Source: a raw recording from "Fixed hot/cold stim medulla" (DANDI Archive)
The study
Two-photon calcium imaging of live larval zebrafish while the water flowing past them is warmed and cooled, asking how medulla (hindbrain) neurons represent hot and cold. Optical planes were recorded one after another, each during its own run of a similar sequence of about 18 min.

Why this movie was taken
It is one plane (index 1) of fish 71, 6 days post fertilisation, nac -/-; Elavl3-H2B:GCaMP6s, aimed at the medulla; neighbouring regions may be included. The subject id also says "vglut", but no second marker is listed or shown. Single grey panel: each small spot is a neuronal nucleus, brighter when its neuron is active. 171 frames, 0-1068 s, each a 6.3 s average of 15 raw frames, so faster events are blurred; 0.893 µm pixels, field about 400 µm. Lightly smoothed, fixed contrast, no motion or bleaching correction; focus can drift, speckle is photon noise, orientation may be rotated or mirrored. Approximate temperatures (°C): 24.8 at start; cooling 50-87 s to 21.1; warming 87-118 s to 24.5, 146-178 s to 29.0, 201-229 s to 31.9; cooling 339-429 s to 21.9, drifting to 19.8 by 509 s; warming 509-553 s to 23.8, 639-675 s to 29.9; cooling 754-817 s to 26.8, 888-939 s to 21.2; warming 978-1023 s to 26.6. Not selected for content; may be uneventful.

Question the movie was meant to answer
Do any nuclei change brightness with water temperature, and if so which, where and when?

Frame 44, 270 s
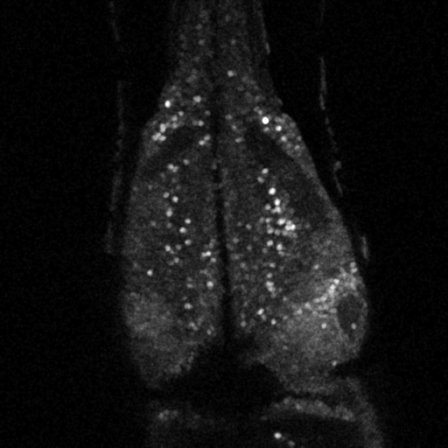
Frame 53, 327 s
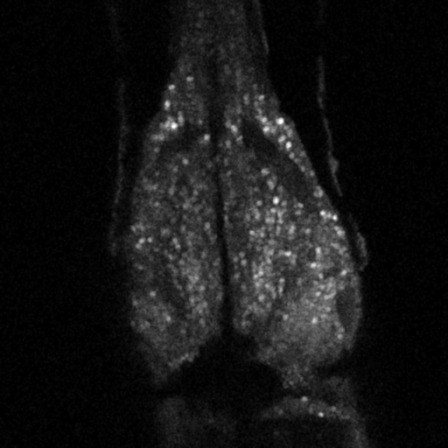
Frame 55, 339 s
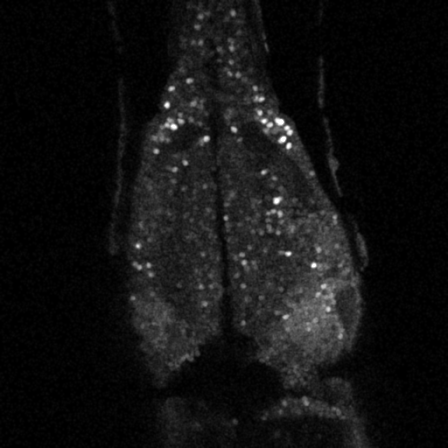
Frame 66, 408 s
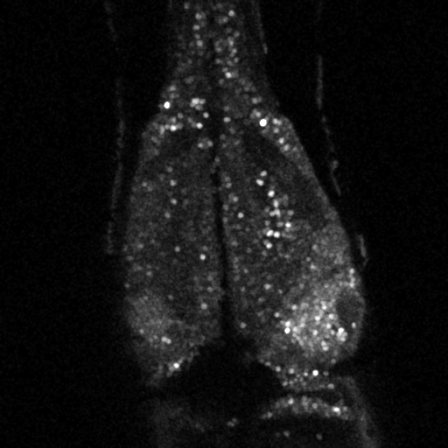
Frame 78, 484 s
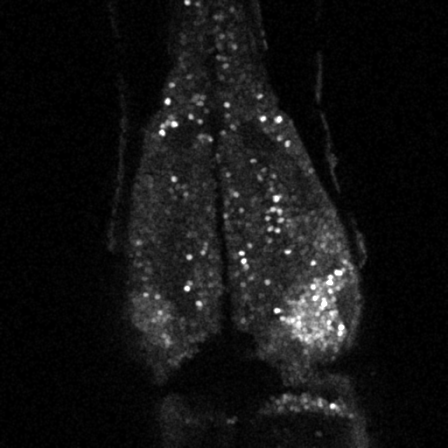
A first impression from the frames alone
The field's margin may respond at both temperature extremes while its core responds only to cold. Margin nuclei are strong in heat (214-239 s, again 666-697 s) when the core is mostly diffuse, but margin nuclei are also bright late in the cold hold at 452-484 s, joining the core after it is already active. They are less prominent at 515 s. Either hot and cold cells intermingle at the boundary, or some margin cells follow deviation from preferred temperature, a U-shaped code. The second option is a guess and would differ from a simple hot/cold map.

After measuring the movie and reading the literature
Hot and cold neurons mix at field's edge
In one plane of one fish, the edge of a hindbrain cell cluster brightens in both hot and cold water, but most of this comes from different neighbouring nuclei rather than from single cells that respond to both, although a few dual cells cannot be ruled out.

The field lies head-ward in the hindbrain beside a dark oval patch. It resembles a granule-cell field, but no marker shows this.

The first reader's observation stands. Averaged over the tail-ward margin, fluorescence is 0.23-0.26 near 25 °C, 0.38 and 0.31 in two warm epochs, and 0.41 and 0.36 in two long cold ones. Cold cells of the core stay flat at 0.06-0.07 in heat, though 3-8 of 36 core ROIs rise in heat.

Does one nucleus do both? The best test, the same cells in a drift-free volume, cannot be run; the plane drifted several pixels. In what can be measured, hot nuclei return in the second warming (72% of 18 within 2 px, chance 8%) and margin maps repeat (r=0.85 hot, 0.58 cold), while hot-cold map correlation is about zero. Hot-cold coincidence (17-28%) is inside the chance range, though always above its mean. At thresholds of 0.08 and above, 0 of 30 margin ROIs are dual. So the margin mainly holds different hot and cold nuclei side by side, and pooling makes the U shape. I put this at 0.8.

Several measurements go the other way. Near-zero correlation means independence, not exclusion. At threshold 0.06, 5 of 30 ROIs are dual, about as many as independence predicts. Heat ROIs also rise modestly in the first long cold epoch (0.149 versus 0.07-0.08). On inspection two of the five look like bleed-through from neighbours; three are unresolved or position-matched but weak. The negative rank correlation (-0.59) is inflated by how ROIs were chosen. Injection shows that strong common dual tuning would be seen, weak or rare would not.

Could the recording have produced it? Yes in part: 6.3 s averaging, smoothing and a thick optical section blend crowded nuclei into false duals, and axial drift can swap cells and hide true ones. The late joining of the margin appears in 1 of 3 cold epochs, the one with large drift; I do not call it physiology.

Hot ROIs fade during sustained warmth (0.304 to 0.149), which fits rate sensitivity or adaptation; this is untested. In fish 72, the only comparable plane, 0 of 72 ROIs are dual, but only 3 are warm, so the warm margin is a one-fish finding.

The record reports no result and no source paper was found. Nearest is PMC10310322, with separate heating and cooling classes and a hindbrain heating-rate class; the mouse insula shows the same pooling pitfall. What is new is only the local arrangement.

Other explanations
1) True U-shaped single cells. For: 5 of 30 ROIs at threshold 0.06, three of them unresolved or position-matched; heat ROIs rise somewhat in cold. Against: 0 of 30 at >=0.08; map correlation near zero; no dual in fish 72, where few warm cells exist to test. A minority of cells about 0.12; the main cause about 0.05.
2) Depth shift exposing other tissue in cold. For: in-plane drift of several px, so axial change is likely; the late joining occurs only in the epoch with the large drift. Against: the cold signal recurs at 930-975 s when in-plane shift was about -2 px, and cold maps repeat (r=0.58). Whole cause of the margin cold signal about 0.08; cause of the apparent delay about 0.5. Depth shift could also swap which cells are in focus and hide true duals: not excluded, and the weaker cold-cold repeat (38% of 16 nuclei, +0.42) fits some such loss.
3) Swimming, motion or flow contributing to the heat signal. There is no behaviour channel. The margin bursts at about 170 s, also in cold-only ROIs. The heat signal lasts across 205-262 s and repeats. About 0.1 as contributor.
4) Bleaching, saturation, display. Saturated pixels 0.045%; signals rise and fall repeatedly. Under 0.02.

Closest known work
Nearest: PMC10310322 (passages read; larval zebrafish imaging with thermal stimuli): separate functional clusters respond to heating and to cooling over slow timescales in forebrain; a cluster computing heating rate is almost exclusively hindbrain; complexity classes are generally intermingled. Same: separate thermal types and a hindbrain heating-rate class. Left as new: the local layout here, a cold-driven core with a mixed warm/cold margin in one hindbrain field, seen in one fish.
PMC9946826 (passages read; mouse insula): overlapping cooling and warming widefield maps are resolved into a heterogeneous mixture of cool-only, warm-only and broadly tuned cells. Same pitfall; different animal and area, and broadly tuned cells exist there.
PMC10624821 (passages read; Drosophila): neurons responding to heating and cooling alike, tracking rate rather than deviation from preference.
PMC12151342 (passages read): zebrafish thermal mixed-selectivity neurons; nothing on this field in the passages.
PMC5985529 and PMC10849091 could not be opened.

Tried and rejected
U-shaped code as main cause: not supported. Hot-cold misregistration as the reason for low overlap: residual offset was <=1.5 px and +/-2 px shifts did not restore correlation. Late joining of the margin: fails in 2 of 3 cold epochs. The negative ROI correlation as proof: not relied on, since ROIs were picked as bright in heat or in cold and ring-subtracted, both of which push it negative. Other planes: no matching field. Opposite-side field: raised in heat (0.148-0.158) and cold (0.123-0.141) versus neutral 0.079-0.117, but unregistered and not resolved into cells. Not run: temperature-blind ROIs, drift-free volume.

